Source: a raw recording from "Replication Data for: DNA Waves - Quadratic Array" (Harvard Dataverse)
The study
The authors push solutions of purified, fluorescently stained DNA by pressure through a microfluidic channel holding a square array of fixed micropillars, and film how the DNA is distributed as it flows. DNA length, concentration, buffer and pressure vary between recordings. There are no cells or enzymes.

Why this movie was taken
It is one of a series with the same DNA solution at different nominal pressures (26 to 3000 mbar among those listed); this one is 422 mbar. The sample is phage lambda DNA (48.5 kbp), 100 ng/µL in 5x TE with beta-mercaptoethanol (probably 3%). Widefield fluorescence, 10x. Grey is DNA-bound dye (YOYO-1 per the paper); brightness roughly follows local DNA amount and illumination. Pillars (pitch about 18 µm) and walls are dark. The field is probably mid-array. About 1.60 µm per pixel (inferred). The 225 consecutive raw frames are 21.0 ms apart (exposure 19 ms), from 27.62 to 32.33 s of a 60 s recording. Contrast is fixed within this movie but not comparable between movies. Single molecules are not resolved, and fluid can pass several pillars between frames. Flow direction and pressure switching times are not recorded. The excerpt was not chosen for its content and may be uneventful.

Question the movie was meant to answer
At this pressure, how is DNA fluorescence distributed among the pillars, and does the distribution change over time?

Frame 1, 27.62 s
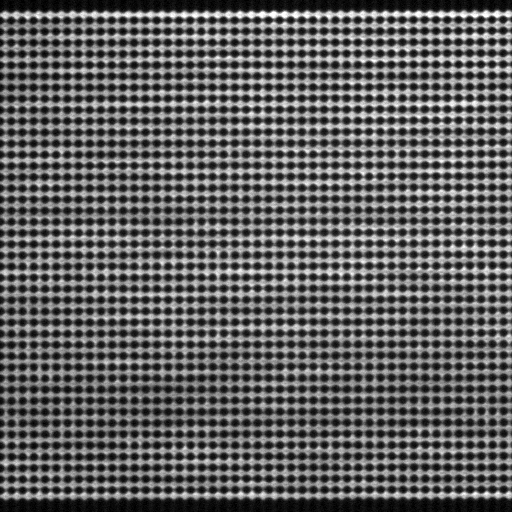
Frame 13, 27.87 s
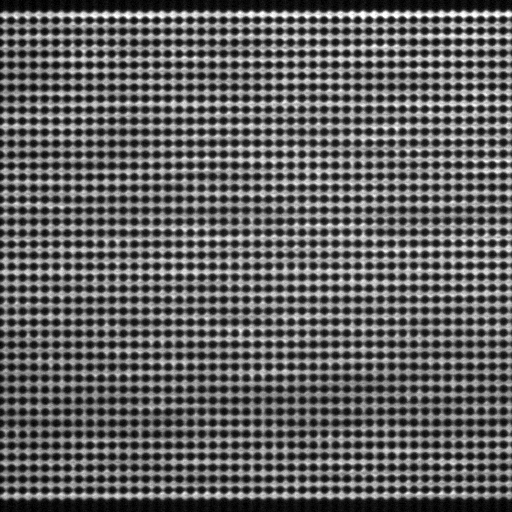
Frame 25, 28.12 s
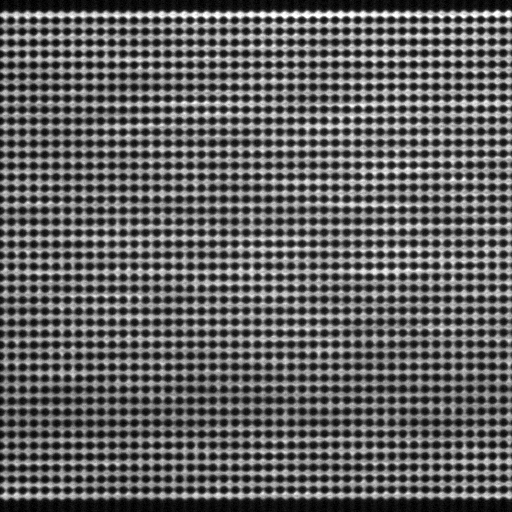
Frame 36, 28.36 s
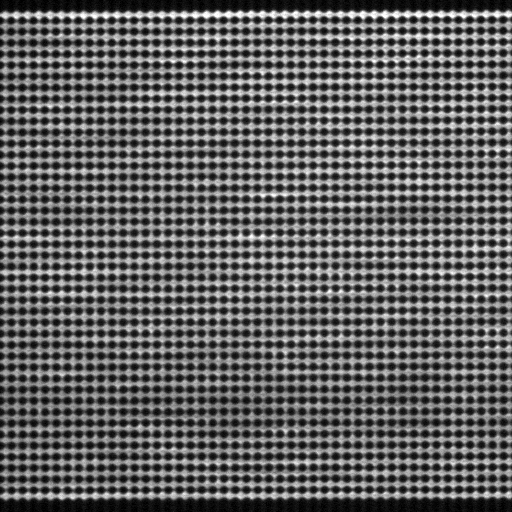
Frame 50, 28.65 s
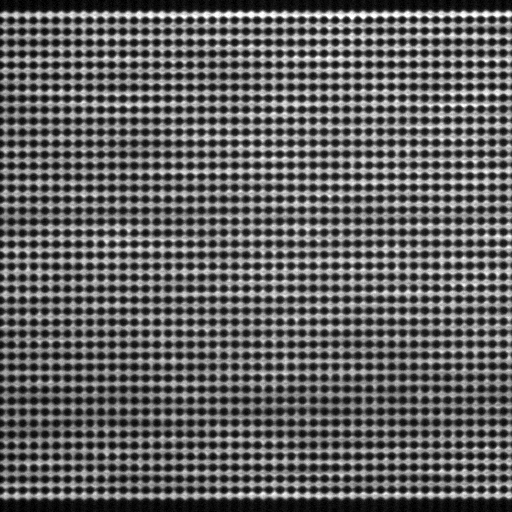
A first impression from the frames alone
DNA-rich pockets in the gaps form a row-bound pattern that creeps upstream against the lane flow. The notes measured pockets every five to six pillars (about 100 µm), creeping upstream at 0.3-0.4 mm/s with a period near 0.3 s, while lane packets run downstream at about 4.3 mm/s. The pattern outlasts many exchanges of lane fluid and neither grows nor dies in 4.7 s. Vortices that fill and shed between pillars are known in similar arrays (PMC10893274), where strong coupling gives device-scale waves. Order held along single rows and only weakly shared with the next would be an early, weakly coupled stage of that behaviour (inference). The main threat is frame-rate aliasing, listed separately.

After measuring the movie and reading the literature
Neighbouring DNA lanes pulse alternately, pattern moving upstream
In one film of DNA solution pushed through a square grid of posts at 422 mbar, the lanes between post rows swell and shrink in turn, each opposite to its neighbours, and this pattern, repeating about every 11 posts and 0.6 s, travels slowly against the flow.

First, the limits. The alternating order is seen in 1 of 5 movies, with no replicate at 422 mbar, no Newtonian control and no film between 26 and 422 or 422 and 1500 mbar. At 1500 and 2000 mbar the two-row alternation was tested and is absent. Mechanism is untested.

DNA solution running through a square array of pillars leaves a dim, DNA-poor pocket between each pillar and the next one downstream, flanked by bright flowing lanes. The first reader saw DNA-rich pockets every five to six pillars creeping upstream. The pixels contain exactly that: 5.5 pillars, 0.33 s, 0.30 mm/s, against lanes running the other way at about 4.1 mm/s.

It is half of the story. The upper and lower halves of each pocket brighten alternately, with period 0.63 s and wavelength 11 pillars; upstream power exceeds its mirror in 43 of 43 rows. The pocket centre brightens twice per cycle, and the reader measured that locked second harmonic.

Nor is it confined to single rows. Adjacent rows are in antiphase in 41 of 42 pairs, partly because they share a lane. The stricter test is rows two apart, which share none: 29 of 41 pairs are significant, all in phase. Lane-centre brightness alternates too. Phase-averaged images show one lane bulging into both flanking pockets while its neighbours shrink. The 'weakly coupled' reading fails for this film; 'early stage' is untested.

Aliasing was the declared threat. A 19 ms exposure would smear a true frequency near 46 Hz so heavily that the observed ±16% would require over 100% modulation. Lattice sampling is disfavoured by mid-lane phase, shuffling removes direction, a planted 3% wave is recovered, and both halves of the excerpt agree.

Upstream excess was not detected at 26 mbar (a 3% planted wave would have been), was strong at 422, weaker and faster at 1500 and 2000, and absent from the band at 3000, where a peak search still found a weak one.

Elastic instability of the pockets is the likely cause. The nearest paper opened, PMC10893274, describes dark gaps, paired vortices that fill and shed, and left-right switching in such arrays; elastic origin here is inferred. Envelopes drift downstream in most rows while crests go upstream, so nothing need be signalled upstream. A link between slow lanes and strong pattern rests on smooth trends and fades on differencing.

I found no upstream, lane-alternating order in the passages read of the sister papers. The source paper was not readable and may contain it. Faster, higher-magnification film at 100-1500 mbar with tracer beads would settle onset and mechanism.

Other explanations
1. Frame-rate aliasing (under 3%). For: lane fluid crosses about 5 pillars per frame. Against: with the stated 19 ms exposure, a true frequency one or two frame rates away is attenuated to 0.07-0.14, so the observed ±16% would need ±113-226% true modulation. Supporting but not exclusive: frequency is higher at higher pressure (1.58, 4.48, 4.76 Hz at 422, 1500, 2000 mbar), though the last two agree within error.
2. Lattice-sampling alias (under 3%): a slow downstream pattern of nearly one-pillar wavelength. Mid-lane versus node phase is -0.14 rad; k=0.09 predicts +0.28, the alias -2.86. The sign misses the simple prediction, but by 0.42 rad against 2.72.
3. Vibration, illumination or drift (under 2%). Whole-field changes were subtracted; frame shuffling removes direction (0.85).
4. Optical blur or shared-lane geometry (under 5% for the 422 alternation). Blur control is in phase, 0.27 at lag 1 and 0.08 at lag 2. A shared lane can give lag-1 antiphase by itself, and this is probably much of what is seen at 1500-2000 mbar; it cannot give 0.64 in phase at lag 2.
5. Vortices filling and shedding independently row by row (about 5% as the full account at 422 mbar). Vortex filling may be the local cycle; row independence is refuted.
6. Newtonian or inertial wake oscillation (about 5%). Low Reynolds number is reported for a related device (PMC9611613); no Newtonian control here.

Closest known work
Nearest: PMC10893274 (opened). Same: lambda DNA in 5x TE, square array (about 7 µm radius pillars, 4 µm gaps), dark gaps in the flow direction, cyclic accumulation and shedding in two gap vortices, left/right switching, frequency rising with flow. Differs: 400 not 100 ng/µL; device-scale waves. Left as new: the two-row by 11-pillar alternation, upstream crest speed and downstream envelope drift, none mentioned in the passages read. It cites Qin et al. for an elastic wave travelling upstream from a cylinder (not opened), so upstream motion as such is known.
PMC10603618 (opened). Same: DNA in pillar arrays, depleted deadzones, a temporal peak near 1 Hz in one flow direction. Differs: triangular pillars, asymmetric vortex pairs; no alternating-lane upstream wave in the passages read.
PMC6368571 (not opened; abstract): elastic waves between two obstacles in a channel. Differs: no lattice.
PMC9611613 (opened): pulsing DNA streams and waves in a pillar array. Differs: no lane-level phase analysis in the passages read.

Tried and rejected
Projection, averaging, excerpting: spectra and coherence come from consecutive raw frames, not projections; the phase-averaged image only illustrates, since averaging on phase must give a cycle. Gamma was inverted; residual nonlinearity could contribute to the harmonic but not to direction or row alternation. Excerpt halves agree. Wave bands were chosen after seeing the spectra; sub-bands show the excess confined to 0.3-2.6 Hz at 422 mbar (3.1 and 17.2).
Controls: frame shuffle 0.85; every third frame 20; waves planted in the 26 mbar movie recovered at 3% (7.5), barely at 1% (1.9). No near-identical successive frames; 0.1% saturated.
Against my reading: two-row alternation absent at 1500 and 2000 mbar; at 3000 mbar a peak search finds a weak upstream excess (1.8 [1.3-2.6], 10.4±3.1 Hz) although the band shows none; at 26 mbar a weak feature at k 0.25, 1.4 Hz (2.4) outside the 422 spot; lag-2 coherence is insignificant in 12 of 41 pairs at 422; mid-lane phase sign; envelope drift is band-sensitive (median 4 or 7 pitches in 0.315 s, 2 of 23 rows upstream in the wide band, some at the search limit), and pooled df/dk (-7, -17) exceeds the within-row median (-3.7). Not analysed further: oblique phases in the 3000 mbar downstream band.
Rejected: gap-sum period as true wavelength; row-bound order; slower lanes as an established effect.

